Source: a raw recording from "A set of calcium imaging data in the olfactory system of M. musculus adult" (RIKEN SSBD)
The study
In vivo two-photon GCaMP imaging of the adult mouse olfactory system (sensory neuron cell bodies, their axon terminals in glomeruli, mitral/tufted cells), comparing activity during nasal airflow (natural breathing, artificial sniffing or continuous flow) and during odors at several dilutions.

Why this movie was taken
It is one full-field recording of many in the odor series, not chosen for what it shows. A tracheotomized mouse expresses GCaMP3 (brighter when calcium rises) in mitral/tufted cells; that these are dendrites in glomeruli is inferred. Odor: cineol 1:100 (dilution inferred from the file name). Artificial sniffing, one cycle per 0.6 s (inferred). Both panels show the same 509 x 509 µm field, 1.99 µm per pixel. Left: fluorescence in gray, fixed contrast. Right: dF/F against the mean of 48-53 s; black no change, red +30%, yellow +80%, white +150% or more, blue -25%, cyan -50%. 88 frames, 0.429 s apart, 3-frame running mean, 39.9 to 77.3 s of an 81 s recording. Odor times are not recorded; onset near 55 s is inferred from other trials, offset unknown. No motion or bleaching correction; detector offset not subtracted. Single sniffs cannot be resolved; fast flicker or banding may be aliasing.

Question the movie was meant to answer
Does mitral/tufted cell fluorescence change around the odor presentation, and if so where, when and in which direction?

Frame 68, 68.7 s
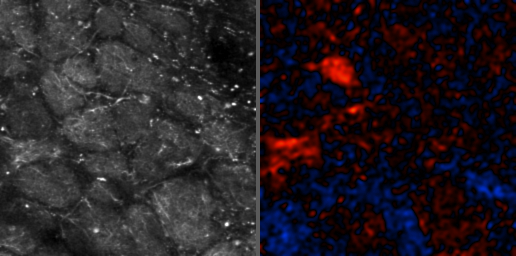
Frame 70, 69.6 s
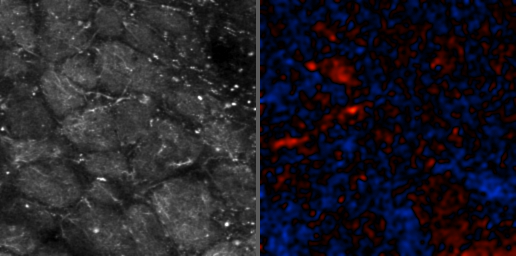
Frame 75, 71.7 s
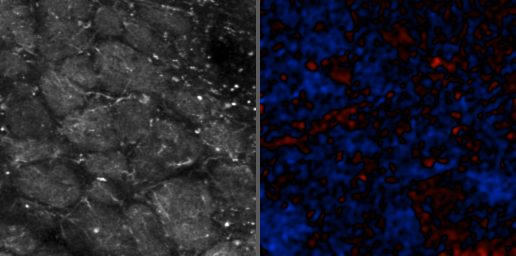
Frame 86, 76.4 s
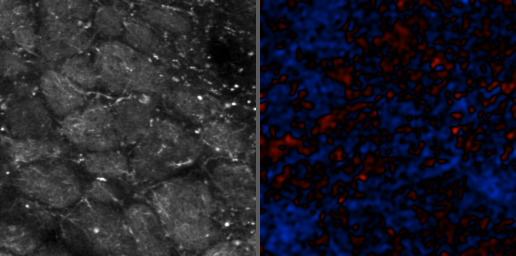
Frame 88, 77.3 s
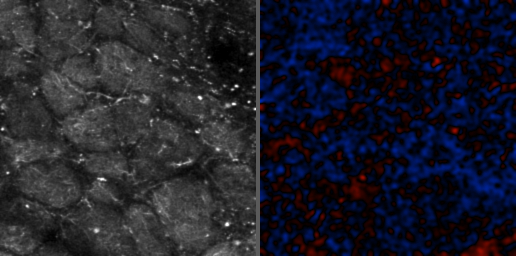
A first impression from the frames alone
The post-odor undershoot does not scale with the size of the preceding response. Seen: the right-edge glomerulus (peak about +125%) falls through reference to about -10% and stays 8-11% low to the end, and the oval and large upper ones settle about 5-8% low. The left-edge glomerulus, with by far the largest and longest response, ends near reference or slightly above, and the small upper one, also among the strongest, stays weakly raised. Established: afterhyperpolarization should generally grow with prior activity or calcium load, and acidification after activity can dim GFP-based indicators. Inference: the mismatch weakens a simple load-driven cause and favors glomerulus-specific inhibition or reduced receptor drive, although slow calcium tails could hide an undershoot in the strongest ones.

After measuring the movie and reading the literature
After-odor dimming poorly tracks response size
After a smell ends, one strongly responding input station (glomerulus) of a mouse's olfactory bulb stayed about 13-16% dimmer than before in 3 of 3 trials while two that responded even more strongly did not dim lastingly, but slow baseline drift could explain much of the smaller dimming elsewhere.

What the movie lacks matters most: there is no blank trial, and when each glomerulus's pre-odor trend is extrapolated and subtracted, only 1 of 24 glomeruli stays more than 4% low in 3 of 3 trials. That extrapolation is harsh, but it limits the claim.

What is seen is this. After the odor ends, at about 67-68 s, the right-edge glomerulus, which had nearly tripled its fluorescence, sits 13% below its starting level in this movie and 14 and 16% below in two further trials of the same field. Detrended, the figures are 6, 9 and 11%. The left-edge glomerulus, with a response integral over three times larger, ends near reference, and the small upper one ends raised. Both exceed the right-edge one in 3 of 3 trials by every measure tried, including absolute change, local background subtraction, median pixel and an earlier baseline. The large upper and oval glomeruli do undershoot by 6-9%, as the first reader said, but much of that is within reach of drift.

Across 24 glomeruli, or 15 responders, neither peak nor integral predicts the post-odor level. The intervals are wide, so a moderate relation is not excluded. Without the three brightest-ending glomeruli, the remaining twelve lean toward what a load account predicts: rho -0.34 with peak, -0.54 after background subtraction, and -0.62 after detrending, the last nominally significant among many tests. The mismatch therefore rests mainly on two exceptions, one of which has clear after-activity in one trial, the other a brief core dip.

Two glomeruli that barely responded also end low in all three trials. One was already falling before the odor, and that trend accounts for nearly all its final loss; the other exceeds its trend in two of three. They are not evidence of odor-linked suppression. Slow spontaneous activity changes are known in mitral cells.

Sideways motion is small, registration barely changes values, little-responding neighbours mostly stay level, and the right-edge glomerulus largely regains relative brightness by the next baseline, assuming trial order. A focal shift in this single plane is not excluded.

A common-gain, load-only cause is disfavoured but not refuted; glomerulus-specific gain is open. Inhibition or reduced receptor drive is plausible, given published suppression with falling glutamate, but wholly untested here. The nearest opened paper is PMC8059884. What remains new is small: one glomerulus with a lasting undershoot and two stronger responders without, in one animal and one odor. The source paper was not reachable.

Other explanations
1. Slow baseline drift or spontaneous decline explains most undershoots except K's (about 25%). For: only K survives detrending at -4% in 3 of 3; P follows its pre-odor slope; field loss 3-4%. Against: K and B are flat or slightly rising after offset rather than continuing to fall; mean pre-odor slope does not predict undershoot across ROIs (rho 0.16, p 0.46).
2. Load-driven afterhyperpolarization or acidification with glomerulus-specific gain, or hidden in C and F (about 20%). For: 11 of 15 responders are below -2% in 3 of 3 trials; rho -0.62 with peak in the 12-ROI detrended set; -0.54 (p 0.07) after background subtraction; C has clear after-activity (+26%) in trial 7; F's core dips briefly. Against: no relation with all 15 responders; F has the largest integral, decays with fitted tau about 0.5 s and then rises. A single common gain is disfavoured mainly by F and C, 2 glomeruli.
3. Focus shift, bleaching or blood-volume absorption as main cause (about 10%). For: lateral drift during odor, post-odor texture correlation 0.91-0.98 against 0.98-0.99 before it. Against: M, T and U show little dimming, sharp outlines, recovery between trials. Blood volume not testable here.

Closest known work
Nearest opened: PMC8059884 (passages): M/T calcium and glutamate in the same glomeruli; overt suppression was sparse and often accompanied glutamate below baseline. Same: repeatable, diverse glomerular suppression. Differs: suppression measured to 0.5 s after offset, not a lasting undershoot against prior response. Left as new: a several-second post-odor undershoot in one glomerulus, absent in two stronger responders, in one animal.
PMC11908152 (opened in part; preprint): glomerulus-specific M/T suppression during odor, scaling with population excitation. Differs: not after odor.
PMC13116878 (passages): stable glomerulus-specific basal activity that can fall, partly airflow-driven. Differs: no post-odor undershoot in passages read.
PMC4254087 (passages): mitral cells spontaneously burst and fall silent for about 100 s; relevant to drift and to C in trial 7.
PMC3610170 (passages): M/T GCaMP2 dynamics, sniffing and habituation.
PMC3578271 (passages): OFF and INHIBITED juxtaglomerular cells.
PMC7335155 (passages): odor antagonism in sensory neurons. PMC6397952 (passages): M/T cells coding concentration decrements. Neither, in the passages read, reports this.
PMC4585128 (opened, only references returned): abstract reports habituation from reduced peripheral input.
PMC3761593 (odor afterimage; cited in a check, not openable): probably nearest on post-odor activity, unread.

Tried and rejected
Withdrawn from my first draft: that P and O, which barely responded, show load-independent odor-linked suppression (P follows its pre-odor trend; O in one trial); and that the K-H pair shows the dissociation (fails with detrending). Also weakened: load as unlikely. Predictors without a significant undetrended rank relation: peak, integral, resting fluorescence, pre-odor level, fluctuation. Adaptation (late/peak) gave r 0.60, p 0.02 (rho 0.48, p 0.08) without C, but rho 0.18, p 0.57 without C, F and Q; not claimed. Averaging and processing: 3-frame means cannot create a 6 s offset; registration hardly changed values; median pixel gives K -12.4 / -13.0 / -15.3%; absolute dF cancels the detector offset and gives the same ordering of K, F and C; single optical plane, so a focal shift is not excluded; the excerpt begins at 39.9 s, so drift before it is unseen, and ends about 10 s after offset. Cannot be run: blank trial, calcium-insensitive channel, sensory-terminal imaging, longer recording.

